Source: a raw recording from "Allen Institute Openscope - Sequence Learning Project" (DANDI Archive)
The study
Head-fixed mice on a running wheel passively watch three 2 s greyscale natural movie clips (A, B, C) while a multi-plane two-photon microscope images four visual cortical areas at two depths each. Sessions in random order come before and after training on the fixed sequence A-B-C. The study asks whether cortical neurons come to predict a learned sequence.

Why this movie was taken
It is one excerpt of many recordings, not chosen for what it shows. Awake male mouse 680787 (110 days old, Cux2-CreERT2;Camk2a-tTA;Ai93(TITL-GCaMP6f)), three earlier training sessions on record, 59 min into a random-order session; primary visual cortex (V1), 259 µm deep. GCaMP6f in upper-layer excitatory neurons brightens when a cell fires. Left: fluorescence, fixed contrast. Right: same field as dF/F against each pixel's median in this clip, 0% black to +36% white, more smoothed. Flickering speckle is noise. 142 frames over 59.26 s, about 0.42 s apart, each averaging 4 raw frames; pixels 1.19 µm. Clips and grey screen follow back to back, 2 s each (first changes: grey 0.8 s, C 2.8 s, grey 4.8 s). The mouse runs throughout (3 s means 26 to 63 cm/s). Motion-corrected by the authors; bleaching uncorrected.

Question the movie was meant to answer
Which cells, if any, change in brightness, when, and is there any relation to the clips, grey screen or running?

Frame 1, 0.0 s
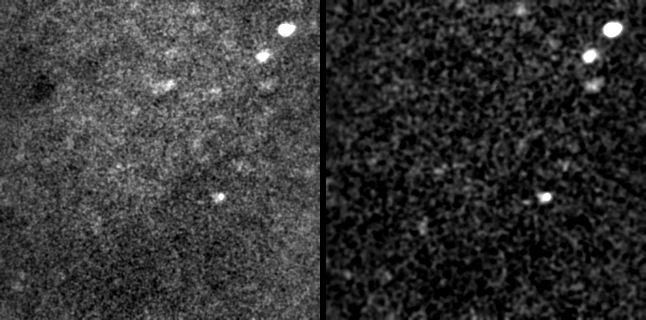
The tissue is the upper layers of V1, where Cux2-lineage excitatory neurons carry GCaMP6f. When such a neuron spikes, calcium enters its soma through voltage-gated channels, binds the sensor and brightens it, and the signal then falls over several hundred milliseconds as calcium is pumped out. These neurons combine thalamocortical and recurrent input under strong local inhibition, so in other V1 recordings each natural scene drives only a few cells strongly, and running often raises their gain. The experiment asks whether firing follows the clips, their order or the animal's state; random order separates a response to a clip from an expectation of it.

Right now the population is sparsely active. Three compact, soma-sized sources, two neighbours near the upper right edge and one lower and more central, stand far above their own medians, so these neurons have probably fired within the last second or so. A weaker source beside the pair is modestly raised. By contrast, a bright patch left of the pair barely registers in dF/F, so it is near its usual level rather than newly active. The dark gap far left is probably a blood vessel. A clip should be on screen until 0.8 s, but one frame cannot link this firing to it, or to running.

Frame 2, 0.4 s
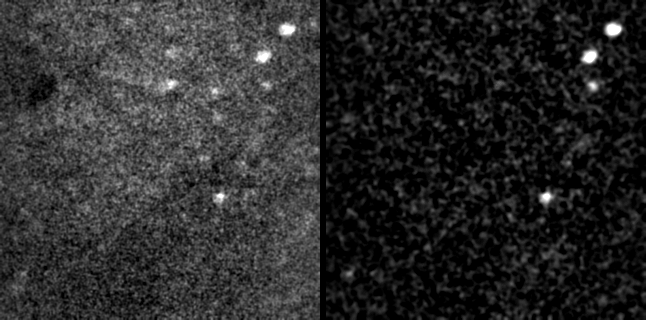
The same few neurons stay active, and no clear new one joins them. The pair at the upper right, the weaker neighbour just below it and the more central cell all remain above their medians. After a brief burst, GCaMP6f in a soma usually loses a sizeable part of its signal in 0.4 s, so the persistence suggests either continued firing or a large calcium load still being cleared. The frames cannot separate these, because the brightest cells exceed the dF/F ceiling, which hides a partial fall. The uppermost cell's bright area shrinks slightly while its partner's holds or grows a little, but both changes are within frame-to-frame flicker.

Several other somata show faintly in the fluorescence, including the patch left of the pair, with little matching dF/F, so they are probably near their usual level. The clip should still be on, so grey onset at 0.8 s will be the first test of whether this activity depends on it.

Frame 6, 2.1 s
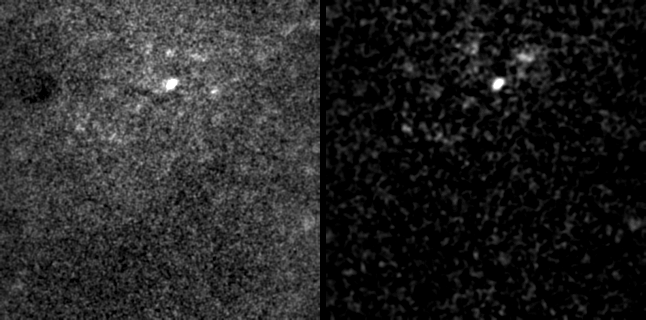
The active set has turned over: the early neurons have stopped firing and a different one has started. The central cell and the weak neighbour are already fading at 0.8 s, and the upper-right pair falls more slowly to near baseline by 1.7 s. This staggered fall fits calcium being pumped out and leaving GCaMP6f after different spike loads, with little new firing. It begins around grey onset, so loss of clip drive is plausible, but the bursts may simply have ended on their own.

A cell near the left edge, below the vessel, is weakly raised (about 10%) only at 1.3 s, 0.5 s after clip A gives way to grey. That delay suits an offset response, but the signal is small and single.

The cell left of the pair, until now near its usual level, rises slightly at 1.7 s and is strongly active by 2.1 s. Its firing therefore begins during grey, roughly a second after onset and before clip C. That is late for a simple offset response, so spontaneous or running-related activity is possible, as is anticipation, but one event cannot decide. Diffuse patches beside it brighten weakly, perhaps neuropil or out-of-focus cells.

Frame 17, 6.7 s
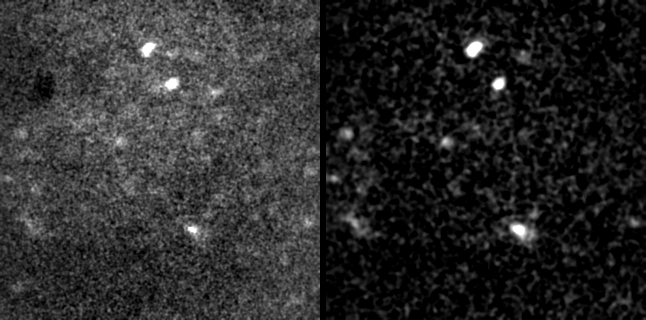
Two upper neurons fire across much of clip C and one falls silent before its end; then a larger, changing group becomes active in the next grey period. The neuron left of the original pair stays bright through C and declines only slowly, from about 25% to 17% above its median, so it is still firing or clearing a large calcium load. It is lowest at 6.3 s, but by 6.7 s it is back near 23%, which requires new spikes.

The cell just above it starts before C, at 2.1–2.5 s, peaks strongly at 3.4 s (about 36%), 0.6 s into C, and is quiet by 5.0 s. It then jumps to about 40% by 5.9 s and grows, while a neighbour to its right (5.9–6.3 s) and another cell just below the vessel (5.5–5.9 s) brighten only briefly. A lower central neuron joins by 6.7 s. The two upper sites, which I called possible neuropil at 2.1 s, now look compact and are probably cells.

These two sites and the neuron below are thus active about 1–2 s into both grey periods. That recurrence favours late-grey drive or anticipation of the regularly timed next item, but the upper cell's first burst peaked in C, and two periods cannot exclude spontaneous or running-related firing.

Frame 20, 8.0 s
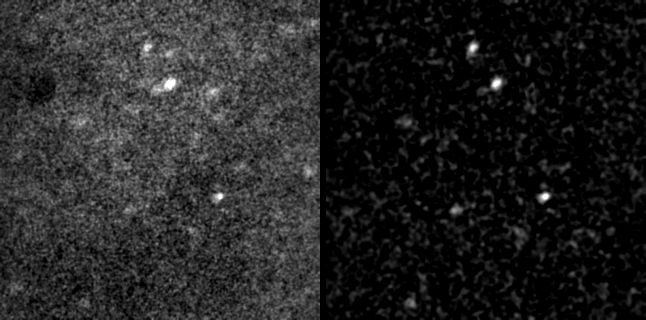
The active set turns over again as clip C returns at 6.8 s. The central neuron that was bright in the first frames, quiet at 6.7 s, is clearly active by 7.1 s and stays so through 8.0 s. That onset fits V1's short visual latency, so C may drive it, and its persistence suggests repeated spiking or a large calcium load. But it was also bright late in clip A at 0.0 s, and the earlier C at 2.8 s drew at most a weak rise, so selectivity for C is not shown. A cell at the right edge brightens mainly at 7.1 s, and the one below the vessel fires again, peaking at 7.6 s; both fade within a frame, as after brief bursts.

The late-grey group shuts down unevenly. The lower central cell is strong at 7.1 s, about half as bright by 7.6 s and near baseline by 8.0 s, while the uppermost cell dims mainly after 7.6 s and the neuron below it only modestly. Falls after the switch fit lost grey-period drive plus calcium clearance, but such spread could equally reflect bursts ending independently. Running continues throughout, so running alone does not explain this turnover, though speed changes could contribute.

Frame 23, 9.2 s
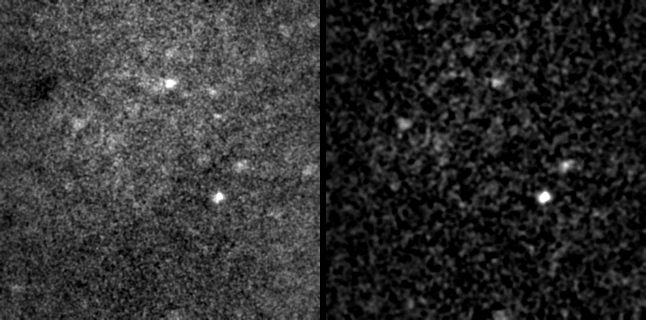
Activity shifts further toward the lower right. The central neuron that switched on again at 7.1 s keeps climbing, from about 25% above its median at 8.0 s to 39% at 9.2 s, so it is still adding spikes late in one clip C and 0.4 s into the next, which starts at 8.8 s. Its firing therefore does not stop at the switch from C to C.

A neighbour just above and right of it, quiet at 8.0 s, fires by 8.4 s and is dimmer by 9.2 s. Starting about 1.6 s into C, it could prefer a late frame of that clip.

The late-grey group shuts down only in part: the uppermost cell is near baseline by 8.8 s, but the one below holds a modest rise through 9.2 s, so it has probably fired a few more spikes. The cell below the vessel is weakly raised again at 9.2 s. A faint brightening of the whole field then could be neuropil input to the new item, or slight focus change.

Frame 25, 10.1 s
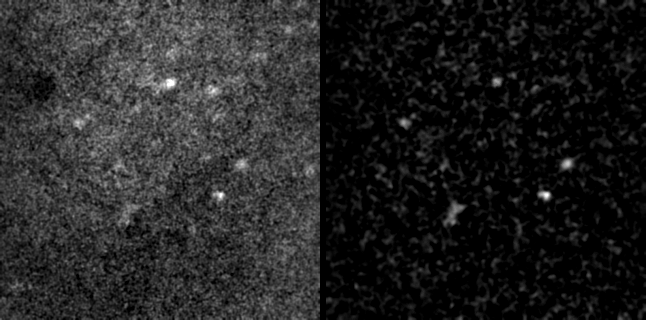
The cell below the vessel fires another brief burst. Weakly raised at 9.2 s, it peaks at 9.7 s and has lost much of that signal by 10.1 s, as expected when a few spikes are followed by calcium clearance. Its 7.6 s peak came at the same delay after the previous switch (0.8–0.9 s). Both items are clip C, so the repetition fits tuning to one part of that clip. But the cell also fired during grey at 5.5–5.9 s and was not clearly raised in the C that began at 2.8 s, so chance timing remains possible.

The central neuron active since 7.1 s is now declining: still strong at 9.7 s, clearly reduced by 10.1 s. This is more than a second into the second C; the fall fits clearance of a large load, perhaps with some continued firing. Its upper-right neighbour dips, then recovers slightly, near the size of flicker.

A faint patch below the centre, weakly raised at 8.0–8.4 s, brightens again at 10.1 s. Its irregular, elongated shape suggests dendrites or a soma with processes. The vessel's contrast and the tissue pattern do not change as it appears, so nothing points to a focus shift.

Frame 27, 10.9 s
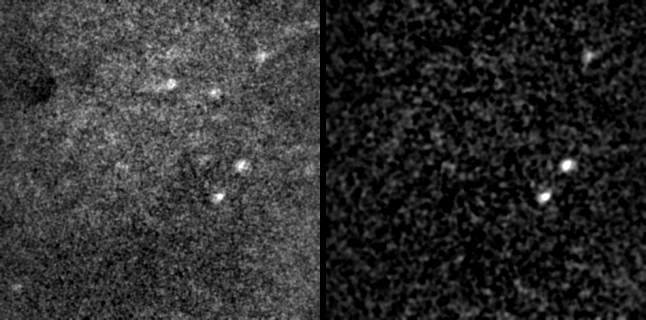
Two neighbouring neurons at the lower right fire again while the other active cells fall quiet. The upper-right neighbour is moderate at 10.1 s, slightly dimmer at 10.5 s, then strongly raised at 10.9 s. The central neuron active since 7.1 s stops declining, is slightly stronger at 10.5 s and stronger still at 10.9 s. Calcium clearance cannot reverse itself, so both have probably added spikes. A third clip C begins at 10.8 s, so it may drive the last rise, but the central neuron had already turned upward, and 0.1 s is barely enough for V1 latency plus sensor rise. Shared local input is an alternative.

The cell below the vessel is near baseline by 10.5 s, completing its brief burst. The elongated patch is largely gone at the same time, as after a few spikes; the tissue pattern stays as well matched as before, so a focus shift is not needed. The lower neuron of the opening pair, silent since 1.7 s, is weakly raised at 10.9 s. The slightly brighter background across the field does not account for it, so it has probably fired a few spikes.

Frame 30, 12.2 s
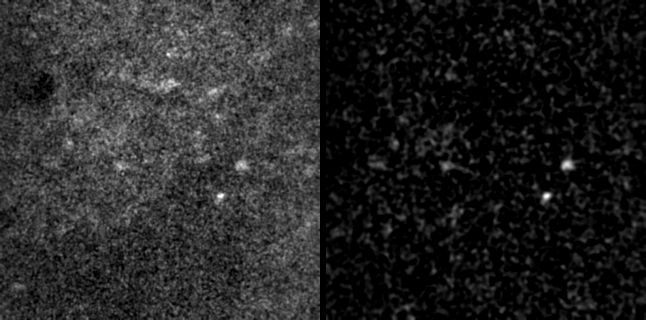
The two lower-right neighbours, which rose together at 10.9 s, now separate, which argues against one common input driving both throughout. The upper-right one loses most of its signal by 11.3 s, a fast fall that fits a short burst followed by calcium clearance, then partly recovers by 12.2 s, probably with a few new spikes. The lower one climbs further to 11.3 s, about 0.5 s into the third C, then declines steadily, so it has probably stopped firing or slowed. Because its rise began before 10.8 s, this C cannot be the only cause.

The weak upper-right cell seen at 10.9 s has mostly faded a frame later. The cell below the vessel fires again, about 0.5–1 s into C (11.3–11.8 s), and is quiet by 12.2 s. It has now fired 0.5–0.9 s into three successive presentations of clip C, which strengthens the case for drive by part of that clip, although each burst is weaker or briefer than a sustained response and it also fired once in grey. A patch above it brightens only at 11.8 s, too briefly to interpret.

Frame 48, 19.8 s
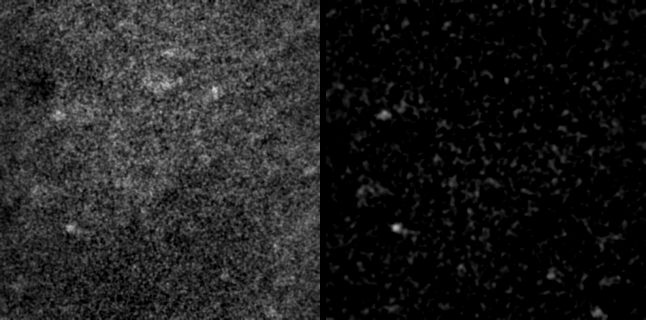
Firing passes through several small groups, and one neuron produces the strongest response of this interval. By 13.4 s, in clip B, the two lower-right neighbours are near baseline, a cell at the right edge is active and one in the lower-left corner is starting. A neuron left of the lower-right pair switches on at 14.3 s, 1.5 s into B, reaches about 50% above its median by 14.7 s and holds near that until 16.0 s. GCaMP6f would have faded in that time after one burst, so the neuron kept spiking into clip C (14.8 s), which did not start it. It falls steeply after 16.4 s, still within C. A cell in the upper right and the lower of the pair are raised briefly at 14.7 s, and two bottom cells at 15.6–16.4 s.

The field then quietens. A lower-right cell fires briefly at 18.1 s. At 18.5 s almost nothing is active and dF/F drops evenly across the whole field, which suits reduced neuropil activity. A lower-left cell is weakly raised at 18.1 s and again from 18.9 to 19.8 s, joined at 19.3 s by two lower-right cells and at 19.8 s by another at left, below the vessel. Clip C begins at 18.8 s, but this staggered group shows no single onset.

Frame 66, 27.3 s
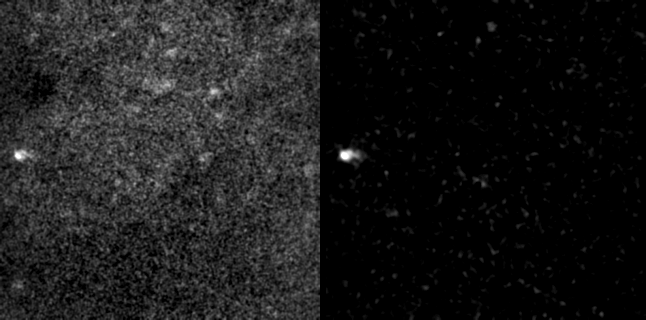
The population falls almost silent, then one neuron at the left edge, below the vessel, fires strongly. Of the two left cells, the upper peaks at 20.2 s and is at baseline by 21.0 s; the lower dips at 20.6 s, rises again at 21.0 s and then fades, so it added spikes before calcium clearance took over. An upper-right neuron fires through 21.0–21.9 s, peaking near 28% at 21.4 s, early in clip A (20.8 s), and is weakly raised again at 25.2 s, 0.4 s into the next A. Otherwise only weak, brief sources appear from 22.3 to 26.9 s. This quiet stretch follows the mouse's slowest running (26–28 cm/s at 18–24 s, against about 60 at first); in other recordings V1 activity tends to rise with running speed [PMC8967903], so reduced drive is possible.

The left-edge neuron is silent at 26.9 s and about 33% above its median at 27.3 s, implying a burst of many spikes 0.5 s after clip A gives way to grey (26.8 s). Its site was weakly raised at the same delay after the first grey onset, which suggests an offset or grey response, but it ignored the grey at 22.8 s. The weaker extension beside it may be a dendrite or a neighbouring cell.

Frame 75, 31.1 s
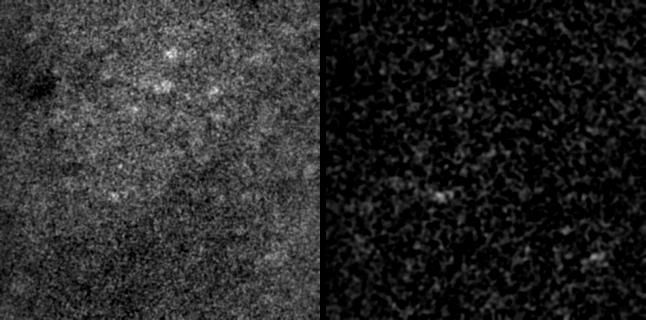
The left-edge neuron stops firing, and a more central neuron below it, the one that fired so strongly at 14.3–16.4 s, fires a much briefer burst. The first remains high at 27.7 s, is only faint by 28.6 s and has gone by 29.4 s, still in or just after the grey screen, as expected when calcium is cleared without many new spikes. Its extension weakens before the soma, which would suit a thin dendrite with more membrane per volume, although a neighbouring cell is still possible.

The second neuron is weakly raised at 29.4 s, about 34% above its median at 29.8 s and less than half that by 30.3 s. That fall is ordinary GCaMP6f clearance after a short burst, and its position and the tissue around it do not shift. It is strongest 1 s into clip C (28.8 s), so it could prefer a mid-clip feature, but its earlier activity began in B and one event cannot show that. A small new rise at 31.1 s suggests a few added spikes.

Other weak sources, including one at lower right at 31.1 s, are not established responses. The broad background rises from its 27.3 s low, evenly across the field.

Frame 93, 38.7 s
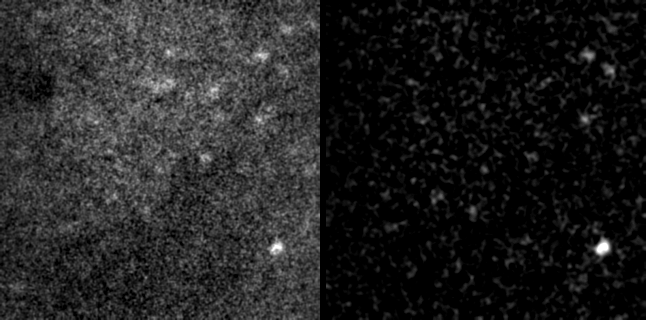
Two lower-right neurons fire strongly at different times, with a near-silent spell between them. The upper one peaks at 32.4 s, has nearly returned to baseline by 33.2 s, then climbs from 33.6 s to a second, larger peak at 34.5 s and is already declining at 34.9 s. Calcium clearance cannot produce that rebound, so it fired a second burst. Both bursts come 1.2–1.7 s into successive presentations of clip C (30.8 and 32.8 s), and a faint rise came 1.5 s into the C before them, so a late part of C may drive it. It was silent through the earlier Cs, so any such drive varies greatly in strength. Its fall begins at about the switch to clip A (34.8 s).

By 36.1 s that neuron is quiet and background dF/F is low. A different neuron, about 21 µm below it, fires at 37.8 s, dips, and is stronger at 38.7 s, so both bursts fall in clip B (36.8 s). The lower cell of the opening pair flares to about 30% at 38.2 s, and the upper-right neuron that fired early in clip A at 21 s is weakly raised again at 35.3 s, 0.5 s into A.

A left-central cell flares at 32.8 and 34.9 s, and the lower-left cell seen at 18–21 s fires again at 37.4–38.2 s. No shared response to the switches emerges.

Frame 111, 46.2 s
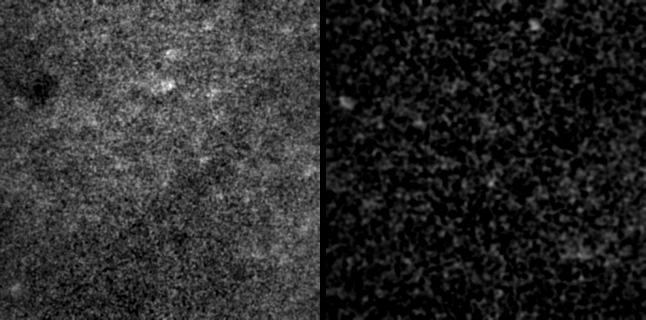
Firing passes between single neurons, with a near-silent sample at 41.2 s. The lower-right neuron active at 38.7 s is weak by 39.5 s and then gone, as calcium clearance predicts. The left-edge neuron below the vessel starts at 39.1 s, peaks near 30% at 39.5 s and fades to 40.8 s. It is the neuron that fired at 27.3 s, and it again begins 0.3–0.7 s after a clip, this time B, gives way to grey (38.8 s). It stays quiet when a second grey screen follows at 40.8 s. That pattern suits a response to the change from clip to grey rather than to any item onset.

The bright upper cell active at 2.1 and 6.7 s fires again, starting at 41.6–42.0 s in the second grey screen. It holds near 20% until 43.7 s, into clip A (42.8 s), then fades. That plateau is too long for one burst, so spikes continued past the switch. A lower-right corner neuron is weakly raised at 42.4 s, peaks near 33% at 42.9 s and is nearly gone by 44.1 s; its first rise precedes A.

Weaker cells flare briefly, at lower right at 44.6 s and below the vessel at 44.6–45.0 s. At 46.2 s the background rises, especially at lower right, through neuropil activity or focus change.

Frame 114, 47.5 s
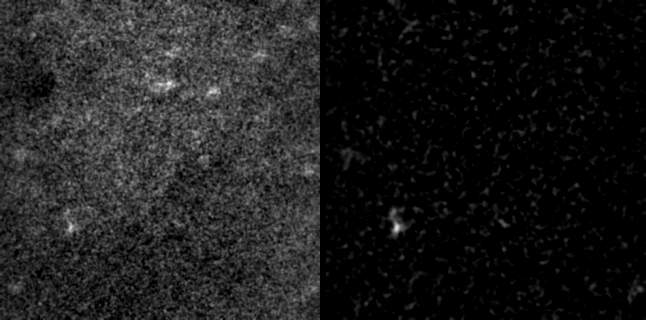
One lower-left neuron fires while the rest of the population is nearly silent. It is undetectable at 46.7 s and about 22% above its median at 47.1 s, so it probably fired a burst of several spikes. The clip-to-grey switch at 46.8 s falls in that gap, and V1 latency plus sensor rise fits, so grey onset may trigger it. But this is the cell that fired at 18–21 s and 37.4 s, within clips, so it does not follow grey consistently.

By 47.5 s the neuron is still bright, with a short extension above it that was absent a frame earlier. This may be a dendrite or a neighbouring cell.

The weak upper-right cell and the one beside the vessel lose most of their signal by 46.7 s, as after brief bursts. Background dF/F falls steadily to 47.5 s, by a similar amount in every part of the field, while the tissue pattern stays aligned and as sharp as before. The vessel stands out slightly less because the tissue around it dims. This favours a shared fall in neuropil signal over a focus shift, though movement cannot be excluded. The left-edge neuron's site shows only a faint rise at 47.5 s, too small to call firing on its own.

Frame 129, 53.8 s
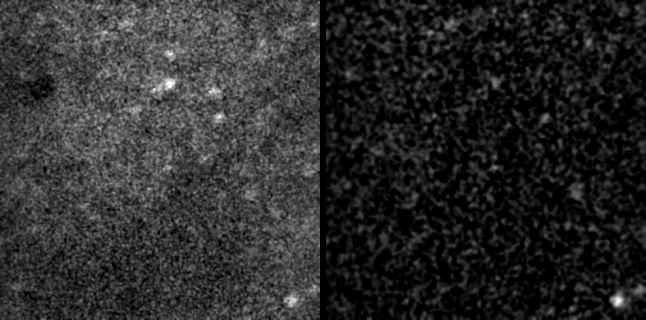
During three grey screens in a row (46.8–52.8 s), activity passes between several neurons that overlap in time but do not start or stop together. The lower-left cell is silent by 48.8 s, as after a brief burst. The left-edge neuron below the vessel rises at 47.9 s to a modest peak at 48.3 s, a later and weaker response than after the grey onsets at 26.8 and 38.8 s, and it ignores the grey-to-grey switches at 48.8 and 50.8 s.

The bright upper cell seen at 2.1, 6.7 and 42.0 s starts at 48.3 s and is strong by 48.8 s. It stays near 20% through 51.3 s and fades to almost nothing by 53.8 s, so it kept spiking beyond one burst. Each of its active periods has begun during grey. That fits late-grey or ongoing drive without a clip, though chance remains.

Its neighbour below and right climbs from weak at 49.6 s to a peak near 34% at 52.5 s, through the grey-to-grey switch at 50.8 s, so spikes accumulated. It stays high as clip B begins at 52.8 s, then loses most of its signal between 53.4 and 53.8 s, an abrupt stop plus calcium clearance. The lower-right corner neuron fires at 48.3 s and is strong from 51.3 to 53.8 s. Neither follows a 2 s cycle. The diffuse rise at 53.8 s may be neuropil or focus.

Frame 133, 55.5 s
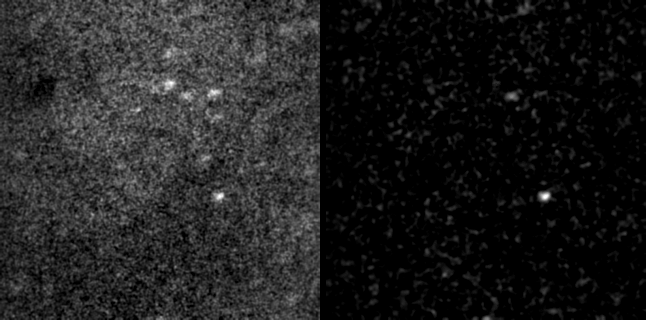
Firing passes from the lower-right corner neuron to two others that switch on almost together but end differently. The corner neuron declines over about a second from 53.8 s and has gone by 55.5 s, as calcium clearance after its last spikes predicts. A cell just below and right of the persistently bright patch is quiet at 54.2 s, far above baseline at 54.6 s and weak by 55.5 s, so it probably fired one compact burst. The central neuron that was active at 0.0 s and from 7.1 to 12.6 s also reappears at 54.6 s, but strengthens through 55.1 and 55.5 s, which implies added spikes.

Both first appear around the switch from clip B to clip A at 54.8 s, nominally 0.2 s before it. Because each sample averages about 0.4 s, late-B drive, anticipation and a very early response to A cannot be cleanly separated. The central neuron's later growth falls within A, the clip that was also on screen when it was bright at 0.0 s, but it ignored the four As in between.

The bright patch's left edge flares only at 54.2 s, and background dF/F then falls steeply across the field, so neuropil activity or focus changed too.

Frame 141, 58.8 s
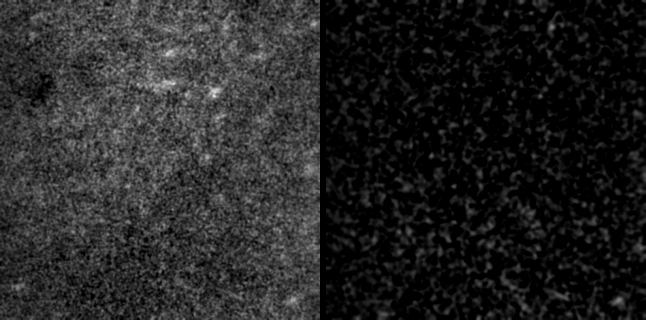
The population drifts toward near silence, with only brief, weak bursts. The central neuron loses most of its signal between 55.5 and 55.9 s and has returned to near baseline by 56.7 s, so it stopped firing while clip A was still on. A lower-right cell, weak at 55.9 s, peaks at 56.7 s and is nearly gone by 57.2 s; its rise precedes the switch to grey at 56.8 s.

The left-edge cell below the vessel is quiet at 56.7 s, raised at 57.2 s, fading at 57.6 s and gone by 58.4 s. It is the neuron active at 27.3, 39.5 and 48.3 s. Its onset, closely bracketed, falls about 0.4 s after clip A gives way to grey. Clear bursts at 27.3 and 39.5 s and weaker rises at 1.3, 48.3 and now 57.2 s all follow a clip-to-grey change, whichever clip came before, so this cell probably responds to clip offset or grey onset, with very variable strength.

The lower-right corner neuron is modestly raised at 58.0–58.4 s and weaker at 58.8 s. The slight lower-field rise at 58.8 s may be neuropil or focus change. One neuron's repeated grey-onset response coexists with staggered bursts elsewhere that show no population-wide locking to the switches.

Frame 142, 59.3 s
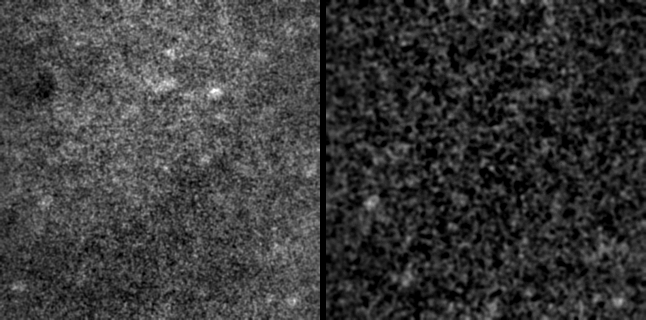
The population stays close to silent as the clip ends, with one weak cell response against a general rise in signal. A cell at left, below the vessel, is undetectable at 58.8 s and modestly raised at 59.3 s, so it has probably fired a few spikes, 0.5 s into clip C (58.8 s). It lies about 60 µm from the left-edge neuron of 57.2 s and is therefore a different cell, so it says nothing about a general onset response. The lower-right corner neuron stays weakly raised, and a diffuse lower-left patch is not secure evidence of firing.

Background dF/F rises by about 5% across the whole field, evenly in every part and more than at any other moment of the minute. Shared neuropil input to the new clip is possible, but smaller swings occurred at other phases of the items and a single last frame cannot separate neuropil from a focus shift. Across the minute, individual neurons clearly fired. One left-edge neuron repeatedly followed clip-to-grey changes, a few others repeated at similar times within one clip, and no response was shared by the population.

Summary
Upper-layer V1 excitatory neurons combine visual and local recurrent input under strong inhibition. Spikes admit calcium and brighten GCaMP6f, and clearance then dims it. Over this minute firing stayed sparse, passing among a few cells at a time. The initial upper-right pair went quiet by 1.7 s, and two upper neurons fired from 2.1 s and again by 5.9–6.7 s. A central neuron, bright at 0.0 s, fired again from 7.1 to 12.6 s and at 54.6–55.5 s. Other strong events came from one neuron at 14.3–16.4 and 29.8 s, a left-edge neuron at 27.3 and 39.5 s, and lower-right neurons at 32.4, 34.5 and 38.7 s. A lower-left cell fired at 18–21, 37.4 and 47.1 s. During three grey screens in a row, the upper neuron (48.8–52.5 s), its neighbour (49.6–53.4 s) and a corner neuron (51.3–54.2 s) stayed active for seconds; two more cells fired at 54.6 s, and near silence followed. Some cells halved in about 0.3–0.5 s, while others kept spiking.

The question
Partly. The movie shows which cells change: compact somata rise 20–50% above their own medians. The clearest link is to grey: the left-edge neuron rose within about 1.5 s of six of seven changes from a clip to grey (strongly at 27.3 and 39.5 s), did not respond to grey-to-grey changes and was quiet during clips. The upper neuron's active periods all began in grey, which is suggestive. Links to clips are weaker: a cell below the vessel fired 0.5–0.9 s into three successive Cs (7.6, 9.7 and 11.3 s), and a lower-right neuron 1.2–1.7 s into two (32.4 and 34.5 s), but other Cs drew nothing clear. No population-wide response recurred. More cells were active when the mouse ran fast (about 60 cm/s, first 12 s) than when slow (26–28 cm/s, 18–24 s); across 3 s bins the rank correlation is about 0.7. This agrees with the positive relation known in V1 [PMC8967903], but one slow drift in speed over a minute cannot establish it, and bleaching and time share that drift.

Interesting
1. The left-edge neuron looks like a clip-offset or grey-onset cell of variable strength (1.3, 27.3, 39.5, 48.3 and 57.2 s, with a marginal rise near 5.9 s). Confidence is moderate: the pattern was noticed after the fact, and the same site did not respond to two clip-to-grey changes in a recording a week earlier, when the mouse sat still. Test all grey onsets, split by running and by preceding clip.

2. The central neuron is probably one cell with unreliable clip drive. In the earlier recording of the same field it fired 1.1–1.7 s into several clip A presentations; here it was bright at that phase of A at 0.0 s, yet later fired mainly in C and missed most As. Other work finds V1 movie responses stable in timing but variable in gain [PMC8397750]. I am confident of the shared position, less so of the cause. Test reliability across all repeats.

3. Broad dF/F swings, low at 18.5, 27.3 and 47.9 s and highest at 59.3 s, occur nearly equally across the field without clear loss of alignment or sharpness, and almost as large swings occur in the recording with a still mouse. Shared neuropil activity is therefore at least as likely as running-driven axial movement; confidence is moderate. Compare with pupil size and an activity-independent fluorophore.

